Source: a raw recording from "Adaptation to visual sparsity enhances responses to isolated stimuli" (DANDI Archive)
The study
The authors use two-photon imaging of genetically targeted neurons in the optic lobe of living, head-fixed Drosophila viewing light and dark patterns, to ask how motion-vision circuits adapt to stimulus sparsity, that is, whether contrast changes are rare and isolated or dense. The optic lobe is built of repeating columns; neighbouring columns serve neighbouring points of the visual field.

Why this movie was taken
It is one of many recordings from several cell types, not chosen for what it shows, and may be uneventful. It shows Mi1 neurons, medulla cells of the ON (brightening) pathway, expressing GCaMP6f (brighter = more calcium; listed genotype +;UASGC6f;R19F01) in a female 2-7 days old. One plane. Top: fluorescence. Bottom: difference from each pixel's clip median (grey none, white brighter, black dimmer). First minute of 7 min: 195 frames, each averaging 4 raw frames, about 0.31 s apart at the stated 13 frames/s (the file also lists 3). Background subtracted and smoothed; large alignment jumps undone in 47 raw frames. Remaining whole-image jumps are not neural activity; paired black and white edges may be tissue motion, and faint stripes stray stimulus light. Bleaching is uncorrected. Stimulus identity and times, scale and orientation are not recorded.

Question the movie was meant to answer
Does Mi1 calcium signal change during this minute, when and where, and do different parts of the field change together or separately?

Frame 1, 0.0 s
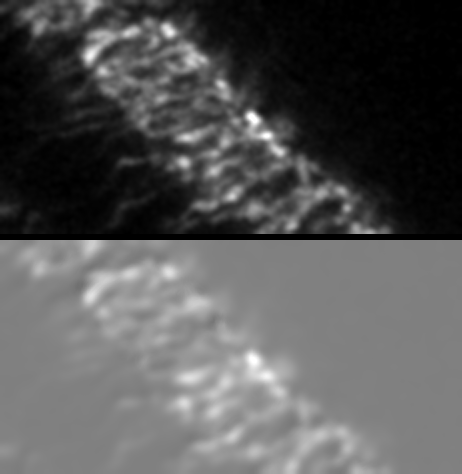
Mi1 neurons repeat about once per medulla column, so this band of neuropil is a sheet of neighbouring cells, each reporting on one point of the fly's view. From other work, photoreceptors inhibit L1 when light rises; L1 then releases less glutamate, and Mi1 depolarises as it is relieved of inhibition. That inhibition depends on GluCl channels, but not only on Mi1's own: Mi1 keeps its ON response when it alone loses GluCl, so parallel pathways, some GABAergic, also contribute [PMC6845231]. Calcium enters its terminals, and Mi1 excites T4, the ON motion detector, with acetylcholine [PMC8891015]. Mi1 arborises in several medulla layers, mainly M1, M5 and M9-10. Here the knots and strands crossing the band are probably arbors and axon segments of many cells, and the fine fibres leaving one side are probably their neurites running to another layer or to cell bodies. The recording can test whether columns respond together, as to a full-field flash, or separately, as to sparse local changes.

At the start, GCaMP6f signal is above its clip median along nearly the whole band, most strongly in a few varicosities on the margin opposite the fibres and more weakly in parts of the interior. That could mean raised calcium in many columns at once, perhaps a response to light onset, but unbleached indicator would also look like this, scaling with resting brightness. A single frame cannot separate them; how quickly and evenly the signal falls will.

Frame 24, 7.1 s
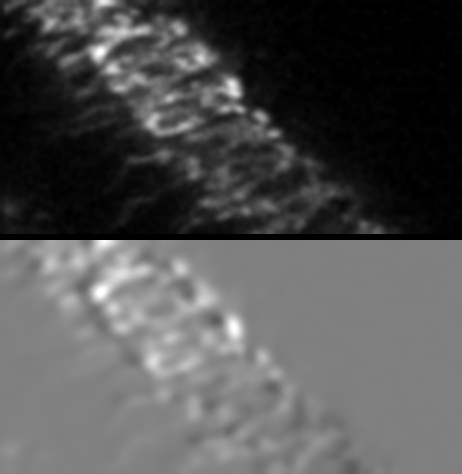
The Mi1 sheet responds twice across nearly its whole length and then in a separate block of neighbouring columns. Calcium rises in every region between 0.0 and 0.3 s, about halves over the next second, then fades slowly. Bleaching cannot raise the signal, so the opening glow is at least partly a shared calcium response, perhaps to light onset.

By 4.0 s calcium climbs at the far lower end, and at 4.3 s almost every column joins, the lower block most strongly, the extreme upper end well and the middle least. The middle clears within a frame, so at 4.6 s only the two ends still stand out, and the far lower end is last to fade. By 5.8 s most arbors are near or below their clip median. A brightening over much of the view, strongest for the lower columns, could cause this.

By 7.1 s a different group, the upper half, is bright. Its signal spans the band's full depth and stops abruptly beside dim neighbours, as expected if whole columns were driven by brightening in part of the visual field. The tissue has also shifted, producing the paired edges, but sideways motion would not brighten only one half; a change in focus could contribute.

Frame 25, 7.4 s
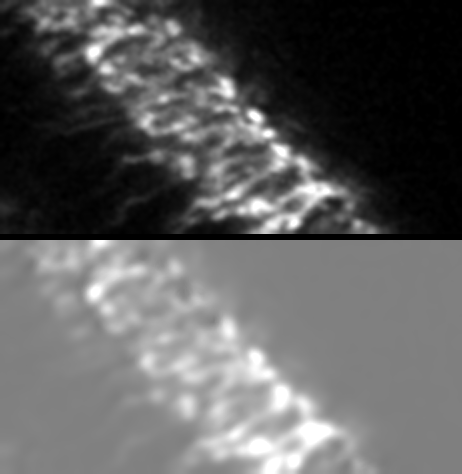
Calcium now rises in the lower columns that stayed dim at 7.1 s, while the upper group remains raised and the middle columns climb further. Within one 0.3 s frame, the lower block goes from near its clip median to the strongest signal in the sheet, about three times that level, from the varicosities along the margin opposite the fibres to the strands crossing the band. Such a quick rise suits GCaMP6f reporting a fresh depolarisation, probably because brightening reached the part of the view these cells sample. The same block responded strongly at 4.3 s, so these cells can be driven again within about 3 s. The far lower end has gained little so far.

The same knots and strands can be traced, only dimmer, in the previous frame, which weakens the focus-change explanation; the small sideways shift cannot explain the gain either. Nearly the whole sheet is now active, but its halves switched on at different times. A moving edge or two separate local light changes could both produce that order.

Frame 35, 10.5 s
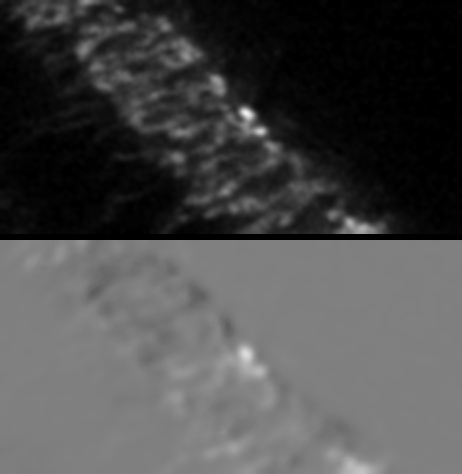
The Mi1 columns clear most of the calcium from their shared response, fast at first and then more slowly. Much of the lower group's gain is gone by 8.0 s, and by 9.5 s most arbors are near their clip median. This fits calcium being pumped out and GCaMP6f releasing it once excitation wanes, either because the light dimmed or because Mi1's response is itself transient; the recording cannot say which. A collapse and recovery within seconds also rules out bleaching as the cause.

The columns do not all settle together. Calcium rises at the far lower end by 8.3 s while its neighbours fall, and partly persists. A pair of marginal varicosities, dim at 8.9 s, peaks around 9.8 s, alongside a weak rise in nearby lower columns, and still stands out at 10.5 s. These are probably small local responses, although the tissue has shifted and a slight focus change could contribute to the pair. The dark edges in the upper half are probably mostly this shift, not inhibition.

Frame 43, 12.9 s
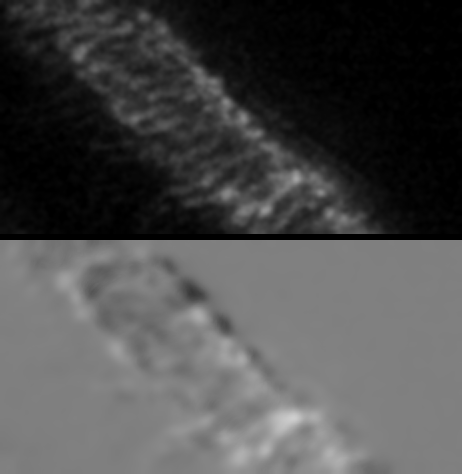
The Mi1 sheet finishes its local responses and then starts a new one in the lower columns. The far lower end loses its raised calcium by about 11.4 s, while the marginal pair stays bright until then and fades by 12.0 s. Because the pair fades with its neighbours holding the same shape and position, calcium decay now looks likelier than a focus change. A weak rise in some upper and middle arbors at 11.7 s is gone one frame later, too brief to call a response. By 12.0 s most columns are near their clip median.

At 12.6 s, calcium rises in a strand near the lower margin and its neighbours while the upper columns stay flat, so this small group was probably driven separately, perhaps by local brightening. At 12.9 s the lower block looks brighter still, but the tissue has jumped and its arbors are smeared, so the size of that gain is uncertain and the dark margin above is not evidence of inhibition.

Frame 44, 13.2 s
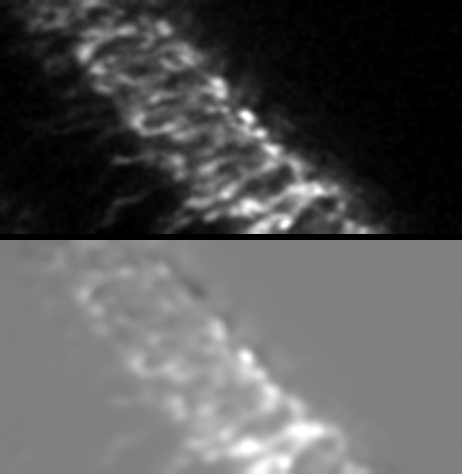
The Mi1 response that began in the lower columns now involves most of the sheet. Calcium in the lower block is far above its clip median, from the marginal varicosities through the crossing strands. The middle marginal varicosities are also strongly raised, and the upper arbors more weakly. Now that the tissue is sharp again, the lower rise suspected at 12.9 s looks real. Sharper focus alone would brighten knots and darken the gaps between them, but here the gaps stay near or above median, so much of the gain is probably calcium; the faint upper rise is least certain.

The lower columns led, being active at 12.6 s while the upper ones were flat, whereas the upper group led around 7.1 s. Columns therefore do not follow one fixed order, which suggests that the order comes from where light changes rather than from a built-in wave. The smear at 12.9 s hides exactly when the others joined.

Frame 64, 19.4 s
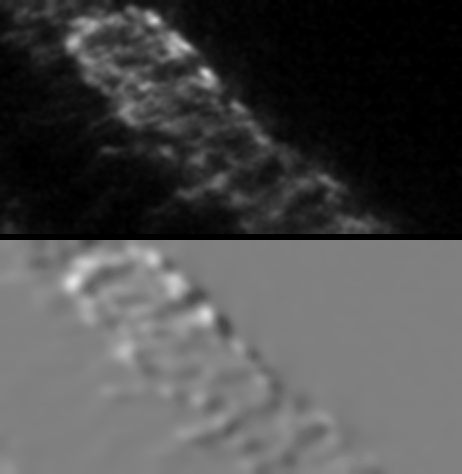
The Mi1 sheet completes the shared response at its two ends, clears it, and returns to small, separate ones. At 13.5 s calcium peaks at the extreme upper end, which was flat at 13.2 s, so activity spread from low to high. The far lower end peaks later still, at 13.8 s, while the block beside it is already fading; that is probably a further local drive. By 14.5 s the marginal pair has faded, but at 14.8 s one lower strand and the marginal varicosity in line with it brighten sharply as their neighbours dim, and they fade by about 15.4 s. Their joint rise suggests that one or a few cells of a column, spanning the band's depth, were driven by a very local light change. By 16.3 s the lower columns are quiet.

Activity then appears in the upper half: at 17.2-17.5 s a compact patch brightens from the margin inward while arbors around it stay near or below their median, and by 18.5 s it has faded. At 19.4 s the upper varicosities brighten again. The tissue has shifted, so the paired edges are motion, but the upper arbors are also brighter in the fluorescence itself while the lower ones are not, so part of this is probably a new, regional calcium rise.

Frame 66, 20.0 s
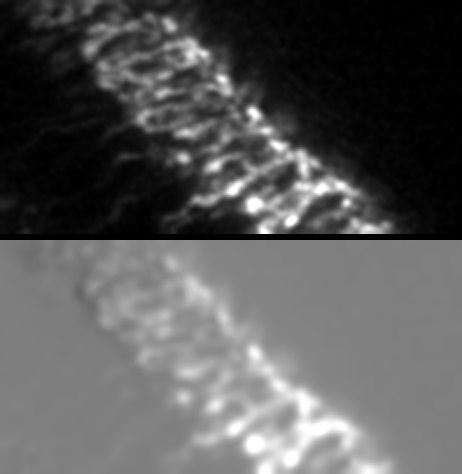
The Mi1 sheet mounts another nearly sheet-wide response, which again passes from the upper columns to the lower ones. At 19.7 s, calcium is raised along almost the whole band, most in the upper marginal varicosities and least at the far lower end. By 20.0 s the lower block has become the strongest, from its marginal varicosities through the crossing strands to the fibre leaving the band, while the upper gain has partly waned. This supports a real calcium rise in the upper arbors at 19.4 s.

The tissue jumped between the last two frames and is now sharper, which may exaggerate individual knots. Still, the lower rise had begun before the jump, and the main strands were traceable, only dimmer, at 19.4 s.

The upper columns also led at about 7.1 s, whereas the lower ones led near 13 s. Brightening moving across the view, or successive regional light changes, could explain this. The last three shared responses come about 6-7 s apart, perhaps reflecting stimulus timing, but the one at 4.3 s does not fit that spacing and three cannot establish a rhythm.

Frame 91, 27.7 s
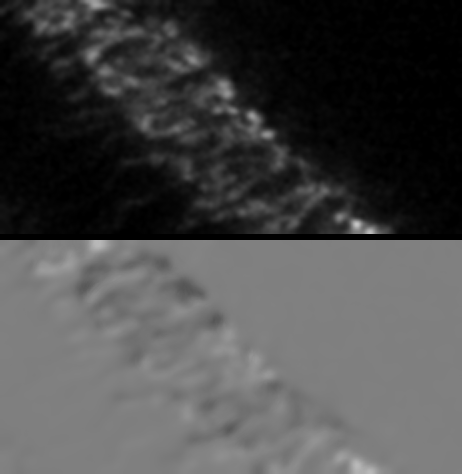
The Mi1 sheet clears its shared calcium rise within about 1.2 s, passes through local responses, then mounts another nearly sheet-wide response, this time led by its lower columns. At 21.2 s the far lower columns are already near baseline, while one crossing strand and its marginal varicosity remain raised just above them. At 22.5 s calcium climbs in the top of the upper block and a few middle varicosities, and the upper gain partly persists to 24.0 s while the middle columns dip below their clip median, perhaps from local darkening. At 24.6-24.9 s a lower strand and its marginal varicosity brighten weakly.

By 25.5 s calcium has risen along most of the band, the lower block to about three times its median and the upper half modestly; at 25.8 s the upper half strengthens and the extreme upper end is strongly raised, as the far lower end fades. The tissue jumps here, but total signal over each half rises, which motion alone cannot do. Following the lower-led response near 13 s by about 12 s and the upper-led one by about 6 s, it suggests a repeated stimulus. Most of the gain has gone by 26.5 s, last at the extreme upper end. By 27.7 s varicosities at the far lower end brighten, probably a separate local response, although tissue shift makes its size uncertain.

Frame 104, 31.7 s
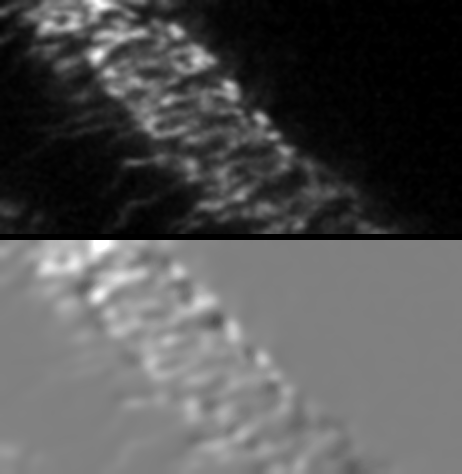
The Mi1 sheet finishes a local response at its far lower end, then starts another nearly sheet-wide one in the upper columns. The rise seen at 27.7 s was real: by 28.3 s calcium fills the strands there as well as the varicosities. A marginal varicosity just above brightens at 28.9 s and fades by 29.5 s, and by 30.5 s the lower response is largely gone.

At 31.1 s, calcium rises slightly in a narrow upper group, from a marginal varicosity across the band's depth, as if one or a few columns were driven. It has faded again by 31.4 s, so it was probably a separate local response rather than the start of what follows. By 31.7 s most columns have joined a new response, with the strongest gain at the extreme upper end, less through the middle and none at the far lower end. That gradient suits activity entering from the upper end, as brightening moving across the view would produce. The arbors barely move during this rise, so motion cannot explain it. It comes about 12 s after the last upper-led response and 6 s after the lower-led one, which supports regular stimulus timing.

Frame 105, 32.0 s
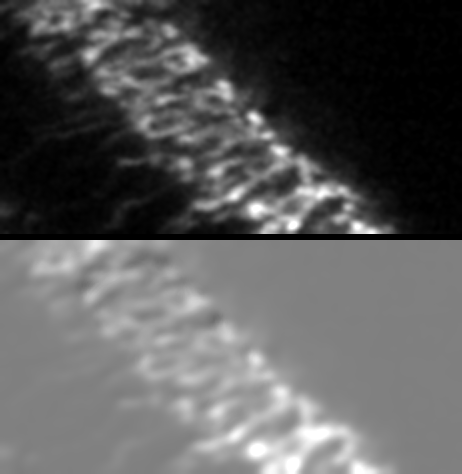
The lower Mi1 columns now join the shared response, completing its spread along the sheet. Within one 0.3 s frame, calcium in the lower block climbs from near its clip median to the strongest signal in the band, about three times that level, filling both marginal varicosities and crossing strands; the far lower end rises too. The extreme upper arbors have begun to fade but stay above their median, and the middle columns remain raised. The tissue shifts slightly sideways, yet the same lower strands were traceable, only much dimmer, at 31.7 s, so most of this gain is probably calcium. The far lower columns had cleared their previous response by about 30.5 s, so they can be strongly driven again soon afterwards.

This is the third response in which upper columns lead and the lower block follows a frame later, after those near 7.4 and 20.0 s. Their spacing of roughly 12 s, with lower-led responses about midway, near 13 and 25.5 s, could reflect a repeated stimulus that alternates direction.

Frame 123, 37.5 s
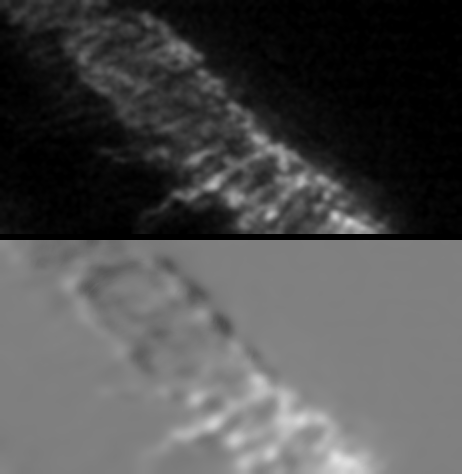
The Mi1 sheet clears its shared calcium rise quickly, passes through a quiet phase of local responses, then starts a new response in its lower columns. By 32.9 s most arbors are near their clip median and only the lower block keeps a weak excess. At 33.5 s one lower strand and the marginal varicosity in line with it brighten strongly for a frame or two, as at 14.8 s, so the same few cells were probably driven again. An upper-middle varicosity and its crossing strand then stand out from about 34.2 to 36.3 s, rising and dipping while the lower columns stay dim, which suits repeated local drive. At 37.2 s a patch of the upper block brightens through its depth and is gone a frame later.

At 37.5 s the lower block is strongly raised from its margin through the crossing strands to the fibre leaving the band, while the upper columns show no clear gain. The tissue has jumped and its arbors are smeared, which explains the paired edges along the upper band. Smearing would dim knots as it fills gaps, yet here both are brighter than at 36.6 s, so the lower rise is probably calcium. Like the responses near 13 and 25.5 s, this one begins low, as local brightening there could produce.

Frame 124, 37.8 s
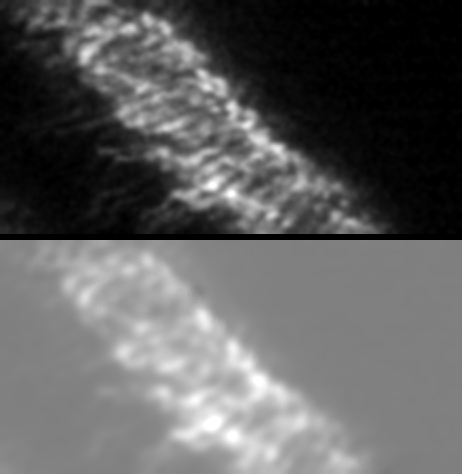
The upper and middle Mi1 columns now join the response that began in the lower block, while calcium is already falling at the far lower end. Within one 0.3 s frame, the upper arbors go from no clear gain to well above their clip median through the band's full depth. The strongest signal moves to middle marginal varicosities and to knots on the fibre side of the lower-middle columns. The tissue has jumped back into sharper focus, which exaggerates individual knots, but the gaps between them are also raised, so most of the upper gain is probably calcium.

This is the third lower-to-upper response, after those near 13 and 25.5 s, and each follows an upper-led response by about 6 s. The upper-led ones also recur about every 12 s, so a repeated stimulus sweeping brightening alternately in opposite directions is plausible. A built-in wave of the sheet would be less likely to reverse each time.

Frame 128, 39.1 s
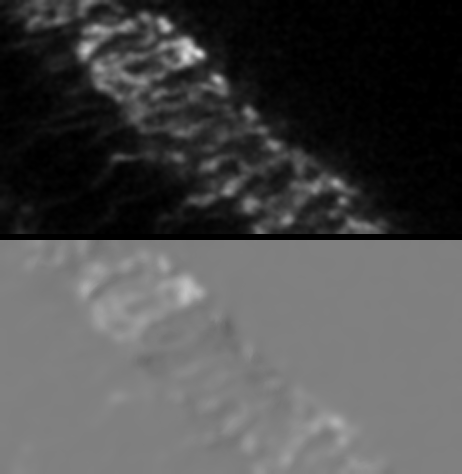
The Mi1 sheet finishes its lower-to-upper response and, as the calcium clears, neighbouring upper columns respond one after another. In the lower and middle columns the gain fades steadily after 37.8 s, and most arbors are near their clip median by 38.8 s. Meanwhile calcium keeps rising at the extreme upper end, which peaks at about 38.5 s along a strand crossing the band's full depth. This late peak supports activity spreading from low to high.

At 38.5 s the block just below that strand is almost flat. One frame later it is raised from its marginal varicosities to the fibre side, while the strand dims. The block holds this gain at 39.1 s, with a sharp border beside columns near or slightly below median. The arbors move little here, so this is probably a fresh, local depolarisation, perhaps from brightening at adjacent points in the view, and its direction does not continue the upward spread. A far lower marginal varicosity also looks slightly brighter at 39.1 s, but one frame is too little to call it a response.

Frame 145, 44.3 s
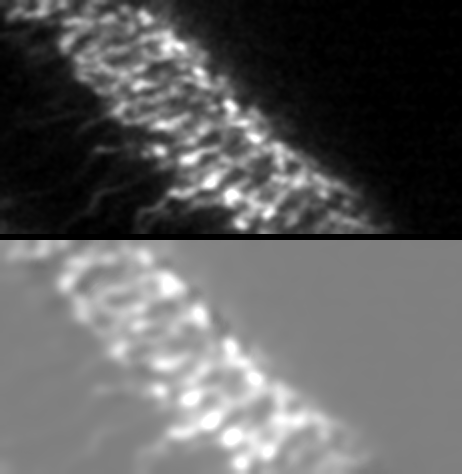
The Mi1 sheet passes from local responses in its upper columns to another response across nearly its whole length. The upper block's calcium falls to about its clip median by 40.0 s. By 40.6-40.9 s the next columns down brighten from a marginal varicosity to the fibre side, while arbors on both sides stay dim. This one-column-scale response has largely faded at 41.8 s, when the upper block is raised again. Redriving the block within about 2 s suggests separate local light changes at neighbouring points in the view. At 42.8 s the lower strand that responded at 33.5 s brightens briefly too.

At 43.4 s the lower columns are near or below their median. At 44.0 s calcium has risen throughout the upper half and hardly at all below, and by 44.3 s nearly every column is strongly raised, most in lower and lower-middle knots, and fibres leaving the band brighten too. The tissue has shifted sideways, but cannot explain gains this broad.

The upper columns therefore led again, although their block was already active locally. Coming about 12 s after the last upper-led response, this strengthens the idea of a repeated stimulus.

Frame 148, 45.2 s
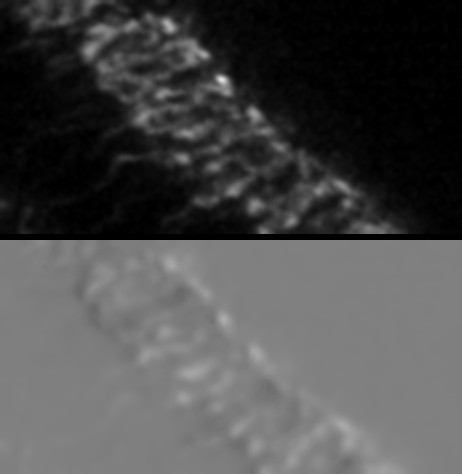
The Mi1 sheet clears its shared response within about 0.9 s, and the order of clearing runs from the upper columns to the lower ones. By 44.6 s the upper arbors have lost most of their calcium gain, while the lower block stays strong and a strand with its marginal varicosities at the far lower end has become brighter than at 44.3 s. The tissue jumped sideways between those frames, so the size of that late gain is uncertain. After that the arbors barely move, and the lower columns dim through 45.2 s without changing shape, as expected for calcium clearance rather than loss of focus.

The early upper decline and late lower peak match the order of onset seen at 44.0-44.3 s, so activity passed from the upper columns to the lower ones. It is the fourth upper-led response at roughly 12 s spacing, consistent with a repeated stimulus. One upper marginal varicosity hardly dims after 44.6 s, perhaps because its cell is still driven locally, though tissue shift makes its excess over median hard to judge.

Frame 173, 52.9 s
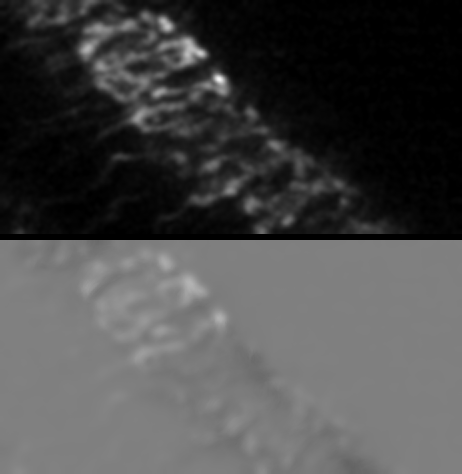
The Mi1 sheet goes through separate upper responses, a broad one led by its lower columns, then local ones again. By 46.5 s most columns are near or slightly below median, including the upper varicosity that lingered at 45.2 s. At 47.7 s calcium fills one narrow upper-middle group, from its marginal varicosity to the fibre side, and rises separately at the extreme upper end. By 49.2 s the narrow group has faded and the top of the upper block is bright, while lower columns sit below median, perhaps from local darkening, though shift contributes at the margin.

At 49.8 s the lower and far lower columns jump to more than twice their median while the extreme upper end stays flat. At 50.2 s almost the whole sheet is raised, and at 50.5 s the extreme upper end peaks as the lower block fades. This low-to-high order, about 6 s after the last upper-led response and 12 s after the lower-led one, fits a repeated stimulus alternating direction. Most of the gain has cleared by 51.7 s. At 52.3-52.6 s the lower strand that responded at 42.8 s brightens beside a raised upper block; at 52.9 s the upper block alone stays raised, with lower columns near or slightly below median, probably from local depolarisations.

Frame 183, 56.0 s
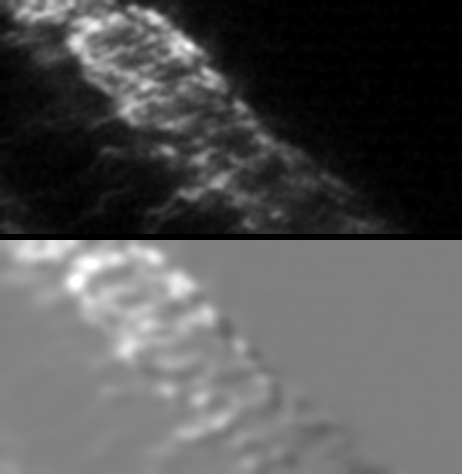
The Mi1 sheet shifts its local activity between neighbouring upper columns, then begins another broad response in its upper half. By 53.5 s the upper block has lost its calcium gain, while the columns just below it brighten; by 53.8 s their marginal varicosity and crossing strand stand out. At 54.5 s calcium is strongest in a strand at the block's top, with a smaller rise at the far lower end. Tissue jumps exaggerate the paired edges, but the top strand is also much brighter in the fluorescence itself. Most of these gains have faded by 55.1-55.4 s, although the top strand stays somewhat raised.

At 56.0 s calcium is up through the upper columns, including the extreme upper end, and in lower-middle knots and the fibres leaving the band, while far lower columns stay near or below median. The arbors look blurred, yet the gaps have brightened too, so motion alone cannot explain this. Coming about 12 s after the response at 44.3 s, it is probably the fifth upper-led response, strengthening the case for a repeated stimulus; whether the lower columns follow is not yet shown.

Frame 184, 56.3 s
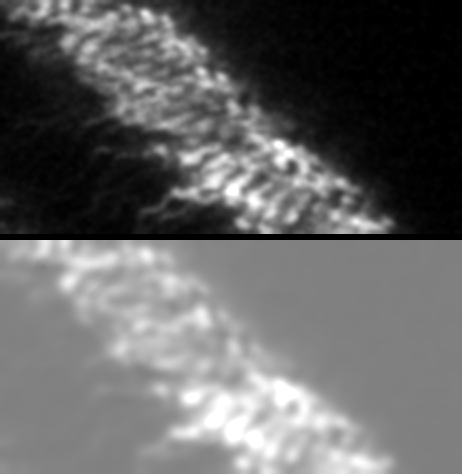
The lower Mi1 columns now follow, which answers the question left at 56.0 s: this is an upper-led response. Within one 0.3 s frame, calcium at the far lower end goes from near or below its clip median to far above it. Together with the lower-middle columns, it now carries the strongest signal in the sheet, more than three times median, from the marginal varicosities through the crossing strands to the fibre side. The upper arbors remain about as strongly raised as before, although a few of their brightest knots look dimmer.

The tissue has shifted, which redistributes signal among individual knots. But the gaps between the lower knots have brightened too, and so has the lower half as a whole, so the lower rise is calcium. The dimmer upper knots are not good evidence that the upper columns have begun to clear.

The upper-to-lower order has now recurred near 7, 20, 32, 44 and 56 s, with lower-led responses about midway between each pair. This roughly 12 s alternation makes a repeated stimulus, perhaps brightening sweeping across the view in opposite directions, the likeliest cause, although lags of about a frame cannot firmly distinguish a smooth sweep from successive regional steps.

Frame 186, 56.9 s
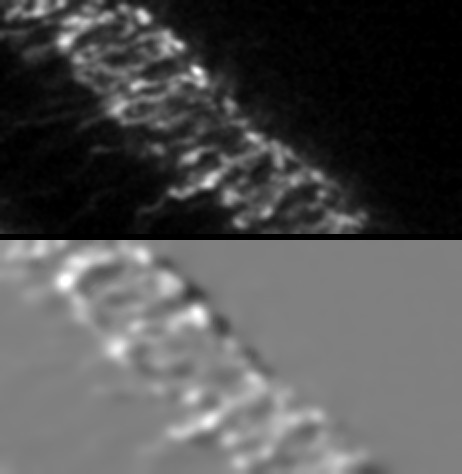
The Mi1 sheet clears its shared calcium rise within about 0.6 s, with the largest drop in the lower block that had responded last. By 56.6 s knots, crossing strands and the gaps between them have all dimmed there, although the same strands can still be traced. Calcium extrusion and GCaMP6f unbinding, once excitation wanes, therefore explain this better than loss of focus. The upper columns, which led, also lose part of their remaining gain.

Clearing is uneven. In the lower-middle columns, one strand still stands out at 56.9 s from the marginal varicosities to the fibre leaving the band, so its cell may hold calcium longer or still be driven.

At 56.9 s the tissue has jumped sideways and sharpened. The bright upper varicosities beside darkened gaps, and the dark edge along the margin, are what that would produce, so they are not good evidence of a new upper response or of inhibition.

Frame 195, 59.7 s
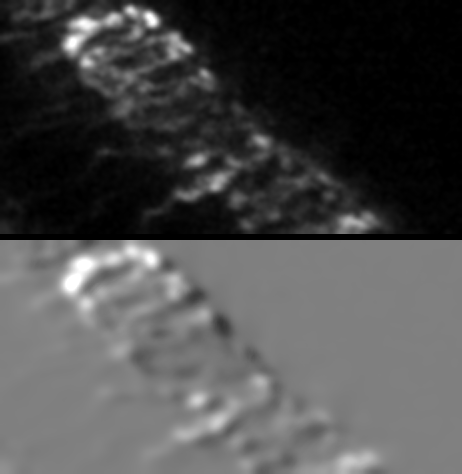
The Mi1 sheet returns to separate local responses, first at its far lower end and then at the top of the upper block. By 57.2-57.8 s the shared calcium rise has cleared and most arbors are near their clip median. By 58.5 s the far lower marginal varicosities are strongly bright while neighbouring columns stay dim, so probably only one or a few columns were driven. They fade through 59.1 s but remain somewhat raised.

At 59.7 s calcium surges in the upper block's top strand, from fibre side to margin, while middle columns sit slightly below median. Sharper focus contributes, but cannot explain so selective a gain. This strand also stood out at 54.5 s, so it was probably redriven within about 5 s. A lower-middle strand and its marginal varicosity brighten too, less certainly, because they flicker with focus.

Over this minute, Mi1 columns respond both nearly together and separately, consistent with broad and local light changes.

